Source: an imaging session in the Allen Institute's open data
# Under a still image, inhibition in visual cortex slowly changes hands

When a pattern appears and then simply stays, one might expect visual cortex to respond and settle within a second or two. The inhibitory neurons in this mouse's primary visual cortex took about fifteen seconds. A tenth of them came on with each new grating and slowly faded. More than half were pushed down and then slowly climbed, so that activity passed from a small set of inhibitory cells to a much larger one while nothing on the screen moved. Meanwhile the population's record of which grating was showing, present almost at once, grew for about six seconds and then held. This cycle repeated through the hour, and it carried on after the mouse had stopped doing the task.

## The cells and the task

Cortical inhibition comes from several families of cells. Parvalbumin (PV) cells inhibit the bodies of excitatory neurons, and somatostatin (SST) cells their dendrites. VIP cells and SST cells inhibit each other. Layer 1, just under the surface, has inhibitory types of its own. In this mouse, a 16-week-old female, the calcium indicator jGCaMP8s was targeted to inhibitory neurons of all kinds. The families were therefore seen together but could not be told apart, and any family name given below to a recorded group is a guess.

Eight planes, each 400 µm wide and 58 to 312 µm deep, were imaged about 9.5 times a second. They held 375 usable cells, after setting aside faint cells, cells seen twice and cells at the drifting edge of the image. Activity is given as the percentage rise of fluorescence over baseline (ΔF/F), and differences as points on that scale. Cells called responsive passed a 1% test against shuffled data, which about four would pass by chance.

The mouse was at the first stage of learning to report visual changes. In this protocol a static, full-screen grating stays on with no blank gaps (Garrett et al., 2020, eLife). Now and then it turned abruptly by 90°, and a lick within a second earned water. Licking too early restarted the trial and postponed the turn. There were 271 turns, 19 of them with free water, and 37 sham turns at which nothing changed. Turns came 7 to 76 seconds apart, with a median of 9. The mouse, its head fixed, was free to run on a disc and did so 82% of the time.

## Two groups trade places over fifteen seconds

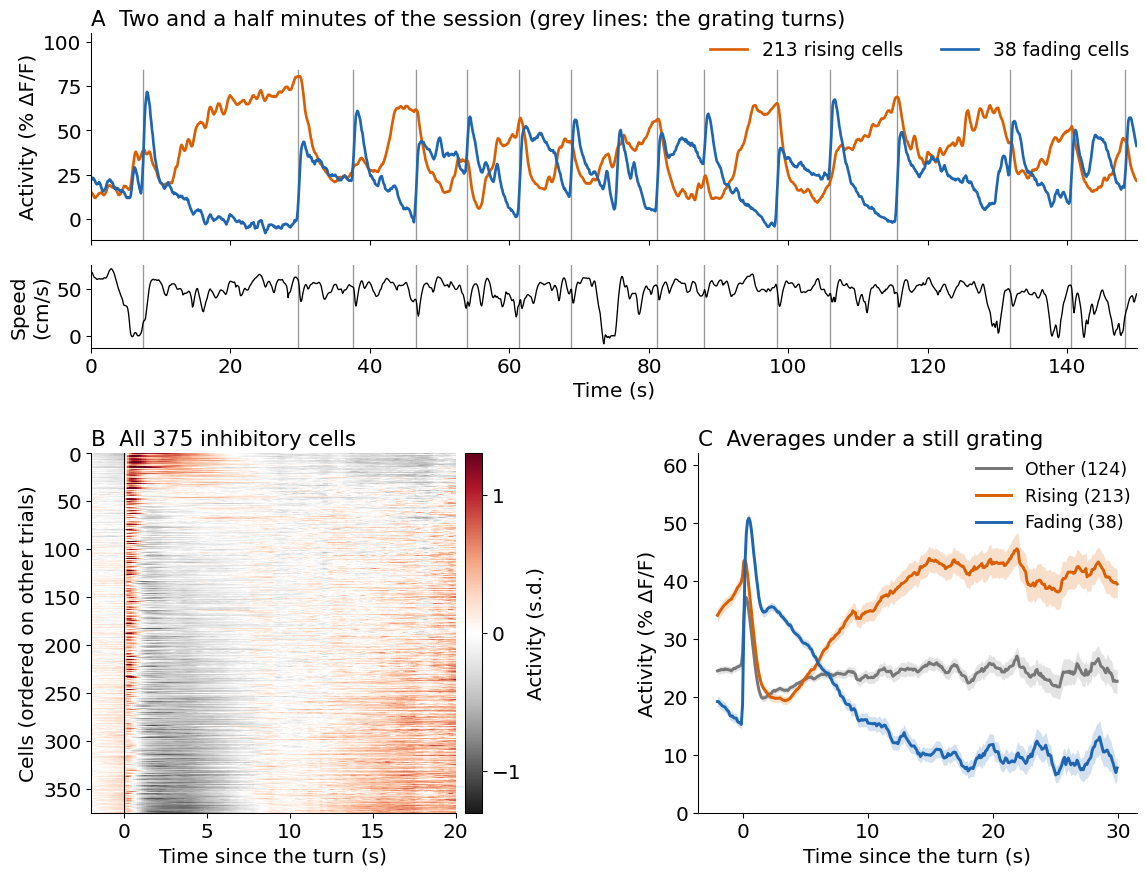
Turns set off a burst in 247 cells (66%), which peaked after about a quarter of a second. Then the cells parted ways. Between an early window (2–5 seconds) and a late one (10–14 seconds), 213 cells (57%) gained activity and 38 (10%) lost it. I call these rising and fading cells. They are the two ends of a continuum, with 124 cells between them.

The fading cells all burst at the turn, stood at 34% three seconds later and sank to 10%. The rising cells dropped to 20% and then climbed to 42%. Because they were so many more, the exchange was unequal, and the average of all cells rose from 22% to 33%. Over the whole hour, the two movements were half complete at similar moments: 7.5 seconds for the fall and 7.6 for the climb, or 7.9 and 8.7 on long gratings alone. The new balance then held, and under gratings more than 30 seconds old the groups stood at 9% and 44%. The indicator is too quick to explain this, since the in-between cells were done with their burst in under two seconds.

The handover is plain on single trials (panel A). Of the 76 gratings that lasted at least 14 seconds, the rising group climbed during 68 and the fading group fell during 72. Each cell's tendency was repeatable between separate halves of the trials (correlation 0.88).

Running and licking do not account for it. Twelve long gratings passed with no lick and no reward, and with the same average running speed early and late, about 38 cm/s. The rising cells climbed during all twelve, on average from 22% to 52%. With the effects of running removed, 194 rising cells and all 38 fading cells still qualified. Also removing everything that licks and rewards could predict halved the climb and left 109 rising and 30 fading cells. That test is harsh, because rewards mark the same moments as turns. Light from the surrounding mesh of fibres is not the source either: subtracting it in full left 198 and 37. It may inflate the burst, though, which then remained in only about 180 cells.

Other work suggests who these cells are. During ten seconds of a drifting grating, most SST cells weaken while VIP and PV cells strengthen (Heintz et al., 2022, Nature Communications). VIP cells also favour weak contrast, and SST cells strong contrast (Millman et al., 2020, eLife). My guess is that a new grating drives SST-like cells, which hold the others down. As their drive adapts, perhaps as early as the retina or thalamus, VIP-like cells and probably some PV cells escape. The climb would then be a slow release from inhibition.

## The image resets the cycle

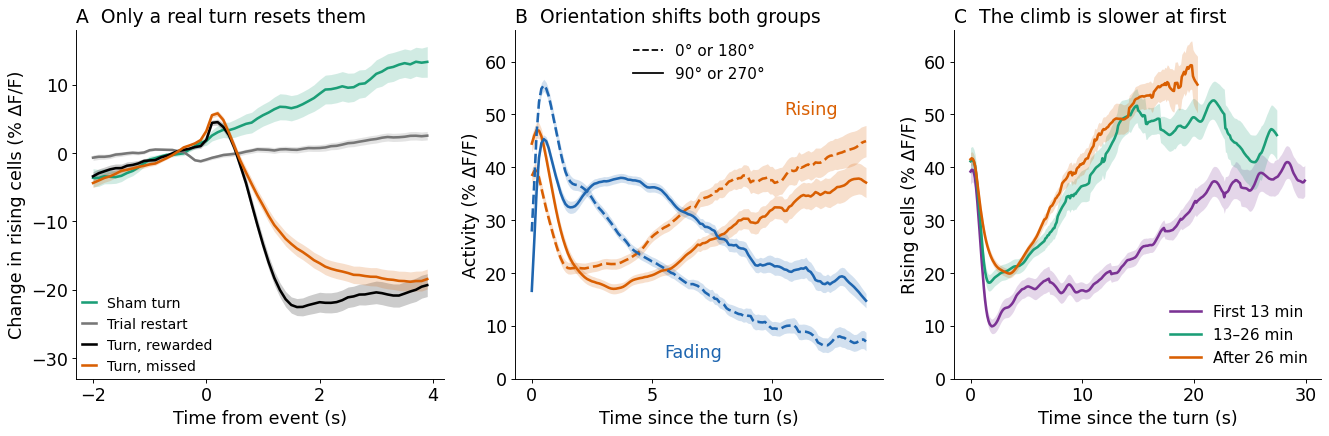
A signal that ramps up before a rewarded event could be anticipation, and VIP cells do ramp up between flashed images later in this training (Garrett et al., 2020). Here the evidence leans towards a sensory cause, chiefly because the climb went on after the mouse had stopped working for water. A turn lowered the rising cells by 18 points within 2–4 seconds, and by the same 18 points when the mouse missed it and got no water. Their level just before a turn did not foretell the answer, being 39% before both hits and misses. They kept climbing through sham turns, by 11 points, and trial restarts did not lower them. But neither event shows on the screen, so a clock restarted by each visible turn would behave the same way.

The two orientations moved the groups in opposite directions, as expected if one holds the other down. The 90° and 270° gratings kept the fading cells going for longer, so that at around five seconds they stood at 35%, against 21% for the other orientation. The same gratings kept the rising cells lower, at 20% against 28%. Even with the average effects of stimulus and behaviour removed, the groups fluctuated in opposite directions, though weakly (correlation −0.22).

Several observations do not fit a simple seesaw. Taken singly, the 0° and 90° gratings left the fading cells 14 points apart but the rising cells level, at 24% and 23%. At the turn, 99 of the rising cells joined the burst before they fell (55 with the light from fibres fully subtracted), so some receive excitation too. The fading cells also had 72 spontaneous bursts under old gratings, typically as running resumed, when an eye movement may have refreshed the image. These left the rising cells only 4 points below their expected level. Opposite inputs from elsewhere could produce the handover without any direct inhibition between the groups.

The grating appeared once and vanished once, presumably from and to a blank screen, so those moments are anecdotes. Its first appearance raised the fading cells by 35 points. Its removal produced no burst in them. During running in the 20 seconds after removal, the rising cells stood at 56% and the fading cells at 1%, close to their 54% and 8% under old gratings late in the session. For these two groups, an old image may be much like no image. Against this, the rising cells were quiet, at 8%, before the first grating of the day.

## The climb was slower at the start of the session

In the first 13 minutes the rising cells took about 15 seconds to get halfway up (95% interval 12–16.5). For the rest of the hour they took about 8 (7.3–9.7). The fading cells changed less, from 9.6 to 7.6 seconds, a difference within the uncertainty. So the groups do not always keep step.

In those first minutes the mouse licked about 74 times a minute and kept postponing the turn. Gratings lasted a median of 30 seconds, against 9 afterwards. The climb was thus slow when waits were long, which is the best evidence here for a timing signal. But a long previous grating could also leave deeper adaptation, and the mouse was running more slowly and licking far more. One session cannot separate these causes. Quitting the task was not the cause, since the half-time had already reached 8.4 seconds in minutes 13–26, while the mouse was still answering well.

## A signal of where the bars lie grows for seconds

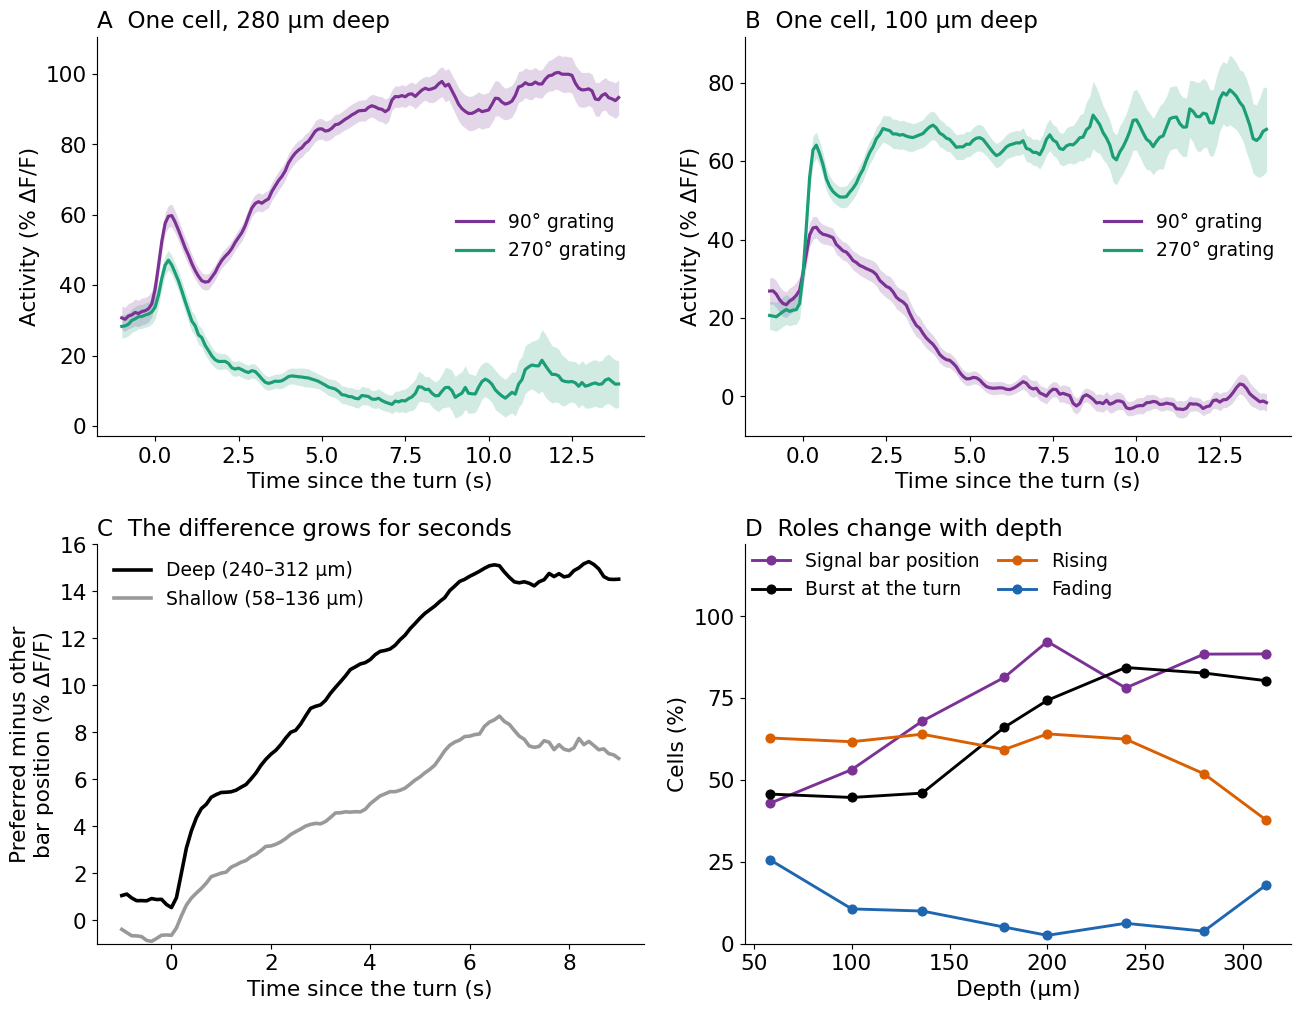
The gratings came at four angles: 0°, 90°, 180° and 270°. A half turn leaves the orientation of static stripes unchanged, and can only alter where the light and dark bars fall. I therefore read any difference within such a pair as sensitivity to bar position, although the screen images were not available to confirm it. A cell that pools many neighbours with different receptive fields, as inhibitory cells are often thought to do, might be expected to ignore this difference.

Most did not. Between 4 and 7 seconds after the turn, 283 cells (75%) distinguished the members of at least one pair. That is at least as many as distinguished the two orientations (242 cells, 65%). Panels A and B show the strongest case in each direction. One cell climbs to about 90% under the 90° grating and sinks to about 10% under its twin, while the other prefers the twin.

The signal arrives quickly, and the surprise is how long it keeps growing. Averaged over all cells, with preferences taken from separate trials, the gap between preferred and other position was 2.4 points during the burst. It grew to 4.3 points at 1–2 seconds and 11.2 at 4–7 seconds, and was still 10.7 at 10–14 seconds. Even the small early gap was informative. Within 0.6 seconds of the turn, the population's activity told 90° from 270° on 97% of held-out trials, and 0° from 180° on 79%. At six seconds the figures were 100% and 94%. At 20 seconds it still identified which of the four gratings was showing in 35 of 40 cases. The burst therefore already says what is there, and the following seconds make the message stronger and spread it across more cells.

Preferences were similar early and late in the hour (correlations 0.75 and 0.77 for the two pairs). They survived the removal of running, licking and background fluorescence. They were also lopsided: 170 cells preferred 90° and 65 preferred 270°. Opposite preferences and a slow build-up both argue against screen light leaking into the microscope.

A plausible mechanism is that this small patch of cortex views only a small part of a coarse grating. Its cells would then share a mostly bright or mostly dark view, which pooling would not cancel. Sustained input about local brightness could gain weight as the response to the change dies away. Slow changes in pupil size or gaze could also contribute, and neither was available here.

## Deeper cells follow the image more closely

The burst and the position signal both became commoner with depth (panel D above). Of 132 cells at 58–136 µm, 45% burst at the turn and 56% signalled bar position. Of 145 cells at 240–312 µm, the figures were 82% and 86%. Fully subtracting the light from fibres narrowed the difference in bursting, to 34% against 59%, and left that in position intact. The deep cells did not simply give cleaner signals. They were somewhat noisier, and orientation sensitivity was equally common above and below (69% and 67%). The upper and lower four planes were scanned by separate beams, but the trend also shows within the upper four.

Rising cells also climbed in a repeatable order. Most reached halfway between 4.7 and 10.5 seconds, and they kept their rank between halves of the trials (correlation 0.80). Deep ones got there at a median of 6.0 seconds, and shallow ones at 8.2. The gradient would fit a growing share of PV cells, and stronger feedforward input, towards layer 4.

Fading cells were commonest at the two extremes. They made up 9 of 35 cells in the top plane and 11 of 61 in the bottom one, but only 18 of 279 in between. The top plane should lie in layer 1, where SST cell bodies are known to be scarce. The fading group is therefore probably more than one cell type.

## The burst outlasts the mouse's interest

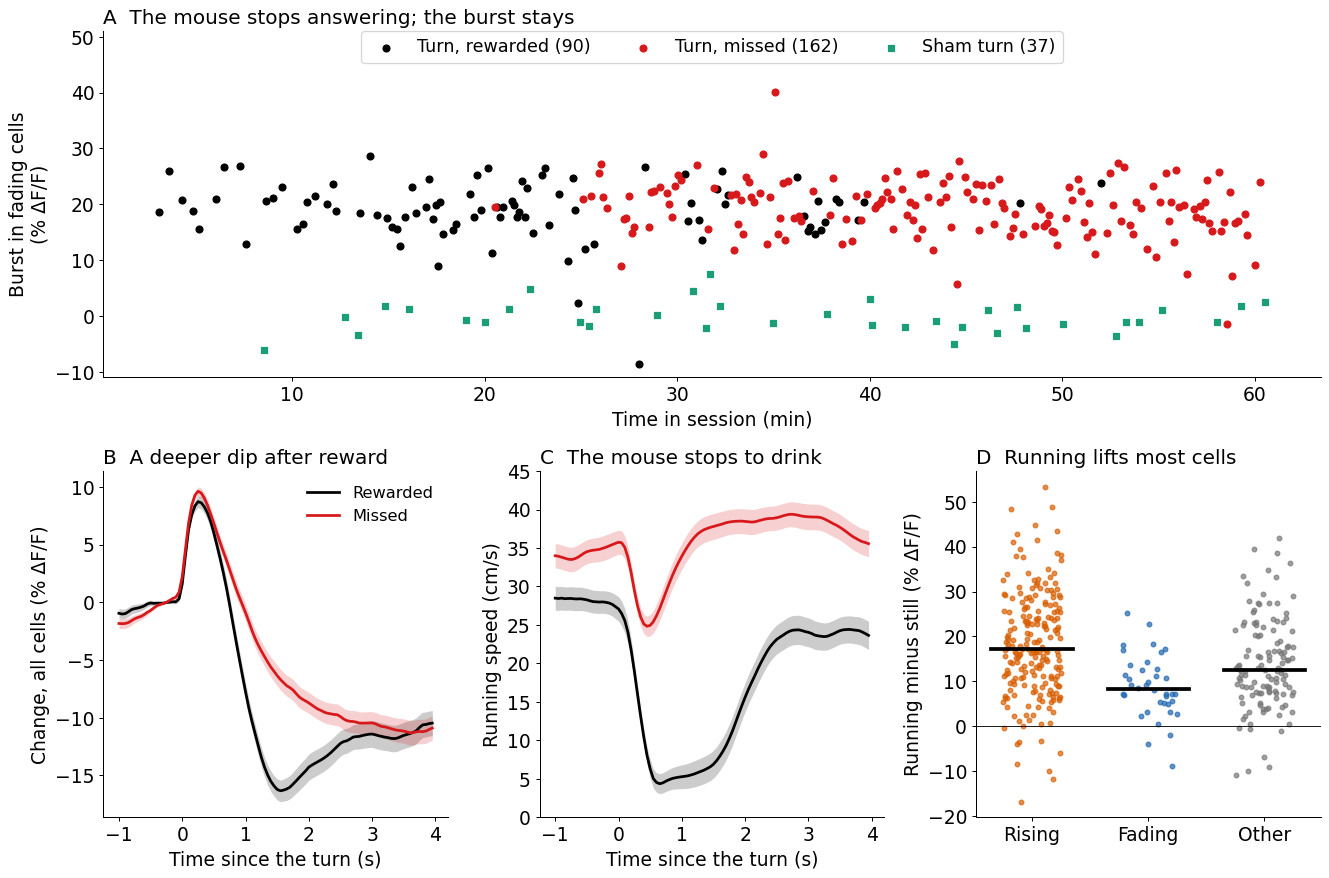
In the first 24 minutes the mouse answered 59 of 60 turns, where its habitual licking would have caught about a third. After minute 40 it answered 2 of 106. It did not seem drowsy, for its average speed had risen from 18 to 40 cm/s. It often left free water untouched for many seconds, which suggests it was no longer thirsty.

The fading cells' burst hardly registered this collapse. Over the first 0.3 seconds, it measured 18.9 points on hits and 19.3 on misses. On 158 of 162 misses it exceeded the largest fluctuation at any sham turn. Nor did it wear out much, measuring 19.8 points in the first 24 minutes and 18.7 after minute 40, although faster running masked a small decline. In minutes 23–39, when hits and misses were interleaved, the burst was if anything slightly smaller on hits.

The mouse may have noticed some of the turns it ignored. On misses without any licking it briefly slowed by about 7 cm/s, against 4 at the few sham turns and none at random moments, although this braking dwindled towards the end. The likeliest reading is that the burst is driven by the image, and that the failure to lick arose beyond these cells.

## Running lifts most cells, and reward adds little

With the stimulus accounted for, 310 cells (83%) were more active during running than during stillness, and only 7 were reliably less active. The median lift was 17 points in rising cells and 8 in fading cells, rough figures because the mouse was still for only a few minutes in all. This agrees with the finding that running raises VIP, SST and PV activity alike during visual stimulation (Pakan et al., 2016, eLife). The effect took seconds to drain away. Population activity was 2 points down in the first half second of a pause, 11 points down at 1–2 seconds and 18 at 2–4 seconds. That lag would suit a slowly changing arousal signal, though calcium decay contributes to it.

Among fading cells, faster was not better. Above 40 cm/s, 16 of the 38 were less active than at 10–30 cm/s, and hardly any were more active. Fast running may tip the balance against them, but it came mostly late in the hour, and within that period alone the effect was uncertain.

Reward has been reported to activate most VIP cells across the cortex early in the learning of an auditory task (Szadai et al., 2022, eLife). Little of that appeared here. In the interleaved period, no cell was more active 1–2.5 seconds after a hit than after a miss, and 46 were less active. Even over the whole session, only 16 cells showed extra activity just after the water arrived. The population instead dipped 7 points further on hits, as the mouse stopped to drink. Allowing for running shrank that dip to 2–3 points, within the noise. A fully expected reward may recruit these cells poorly, or the stop may hide a small response.

## What this suggests

In this one mouse, the make-up of inhibitory activity depended on how long the image had been still. That age alone predicted about a third of the variation in each group's mean activity, on held-out data. Running alone predicted 10–13%. Experiments that flash images for a fraction of a second would see only the opening of this cycle.

If the guessed identities are right, a fresh image brings strong inhibition onto the dendrites of excitatory cells, and an old one gradually lifts it, while any PV cells in the rising group add inhibition at the cell body. Excitatory cells were not recorded, so that remains a hypothesis. It makes a simple prediction: silencing SST cells just after a turn should let the rising cells come up seconds early.

